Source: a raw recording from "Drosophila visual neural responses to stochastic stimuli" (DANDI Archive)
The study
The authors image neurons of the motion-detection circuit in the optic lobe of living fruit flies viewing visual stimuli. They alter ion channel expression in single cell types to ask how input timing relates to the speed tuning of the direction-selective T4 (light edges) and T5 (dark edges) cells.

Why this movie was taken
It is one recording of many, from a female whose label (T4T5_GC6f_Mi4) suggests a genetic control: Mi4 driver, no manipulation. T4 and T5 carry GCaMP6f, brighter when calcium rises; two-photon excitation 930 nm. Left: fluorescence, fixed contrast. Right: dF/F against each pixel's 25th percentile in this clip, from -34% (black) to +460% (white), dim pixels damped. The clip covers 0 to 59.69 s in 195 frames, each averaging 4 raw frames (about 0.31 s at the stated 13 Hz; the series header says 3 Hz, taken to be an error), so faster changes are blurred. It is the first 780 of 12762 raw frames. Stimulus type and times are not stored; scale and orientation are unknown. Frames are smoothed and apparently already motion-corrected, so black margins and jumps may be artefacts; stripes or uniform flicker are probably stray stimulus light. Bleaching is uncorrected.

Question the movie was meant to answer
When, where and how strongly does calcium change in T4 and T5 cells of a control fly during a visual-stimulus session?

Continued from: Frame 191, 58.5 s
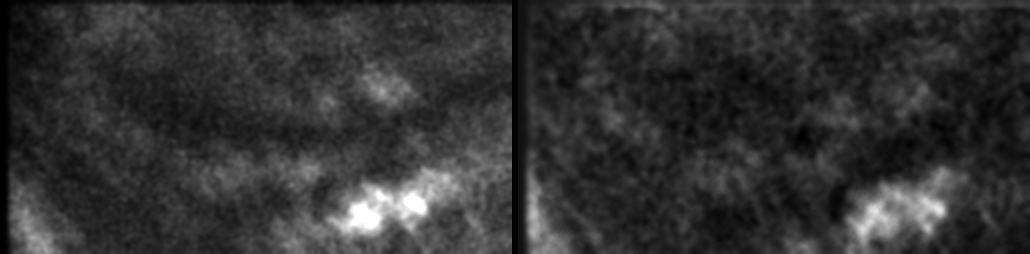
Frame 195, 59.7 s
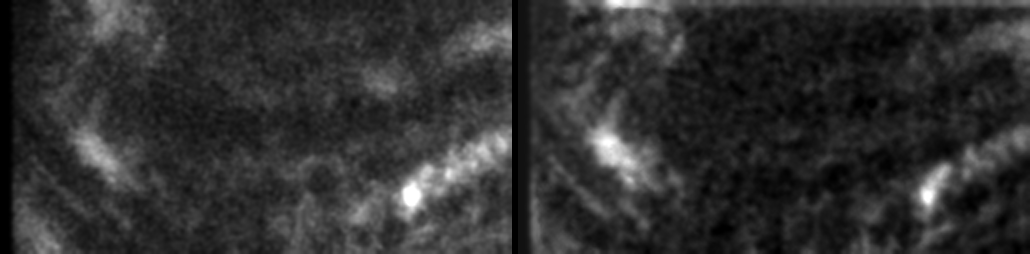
The fifth calcium episode passes from the lowest band to the second group of T4/T5 processes, as the first episode did. In the lowest band, the first clump fades from 59.1 s, while the second keeps a compact bright spot and a beaded chain to its right stays moderately raised. The beads are probably terminals or neurite swellings, clearest in crisp frames. On the opposite side, the upper end of the oblique arm rises faintly at 59.4 s and surges by 59.7 s, with a patch by the upper edge. The lower-left corner recovers.

The same handover came at 10.8 to 11.1 s, again about 49 s earlier, so this third match strengthens the case for a repeating stimulus sequence. The spot's persistence also recurs, so it probably reflects sustained input or slow calcium clearance in those cells.

The field margin shifts and fine streaks appear nearby, so depth may exaggerate the surge, but raw fluorescence rises locally too. The clip ends before this wave can descend the arm.

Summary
T4 and T5 cells compare differently delayed inputs, Mi4 among those to T4, and raise calcium when an edge moves in their preferred direction across their patch of visual space. GCaMP6f in the banded neuropil shows a quiet population interrupted by five strong episodes.

- 8-15 s: Calcium rose in scattered groups, then travelled rightward along the lowest band. A second wave descended the oblique arm from 10.8 s, turned right into the lowest band and ended near the right edge of the field. Diffuse background light rose.
- 22-29 s: After a weak start, another rightward wave ran down the oblique arm (23.1-23.4 s) and along the lowest band while the background light fell.
- 32-37 s: Widely separated groups rose together as the background brightened again, then activity ran leftward in the two bands flanking the dark lane, to a peak at 35.4 s.
- 45-49 s: Activity again ran leftward, and the background light fell by its end.
- 56.6 s to the end: The first episode's opening replayed about 49 s later.

Between episodes the cells rested, under either a low or a raised pedestal. The raised one was strongest in dim tissue, so it is probably display light. Five other control flies show a broadly similar schedule of background light. This suggests moving bright edges (probably driving T4) alternating with dark edges (probably driving T5), first one way and then the other.

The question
The movie answers this partly. When and where are fairly clear: strong responses come at 8.0-14.5, 23.1-28.0, 32.3-35.7, 45.5-48.6 and 56.6-59.7 s (the last is cut off). They move through small groups of processes, with rightward waves mainly in the oblique arm and lowest band and leftward waves mainly in the bands beside the dark lane. Strength is approximate: most tissue stays near zero dF/F, many groups are moderate, and the strongest reach the displayed limit of +460% (as at 11.1-12.0, 33.5, 35.4 and 58.2 s), so their true peaks may be higher. Depth shifts, stray light, the clip-based baseline and bleaching limit precision. Without stimulus records or separate T4 and T5 labels, speed tuning and direction in visual space cannot be read. One control clip cannot show Mi4's role.

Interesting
1. Opposite sweeps use neighbouring bands. In the left and central field, the oblique arm and lowest band averaged peaks of about 270% in the first rightward wave and 90% in the third episode, while the band beneath the lane showed about 70% and 260%. The pattern held for the second and fourth episodes. This fits lobula plate layers, each receiving T4 and T5 axons of one preferred direction (PMC5582866). I am fairly sure of the segregation, less so of the layer identity. At the right edge the bands overlap. Bars in known directions, with anatomical layer markers, would test it.

2. One lowest-band clump outlasts its neighbours. It stays bright from about 9.5 to 11.7 s and again from 58.5 to 59.7 s, whereas the upper end of the oblique arm falls to about a third of its peak in 0.6 s. Sustained input, a second edge or slow local calcium clearance could explain this. I am fairly sure it recurs, with only two passes. Brief flashes or edges of varied speed, imaged faster alongside a glutamate or voltage sensor, could separate these causes.

3. Activity is paired across the dark lane. Clusters face each other at 34.5-35.4 s, and a thin active bridge joins two at 46.8 s. In the rightward waves the partner of the oblique arm instead lies by the upper edge. If these are four lobula plate layers, an edge moving obliquely to the cardinal axes could drive two layers at once, and its reversal the other two. I am moderately sure of the pairing, unsure of the cause. Edges at many angles, or sparse single-cell labelling with volume imaging, would show it.

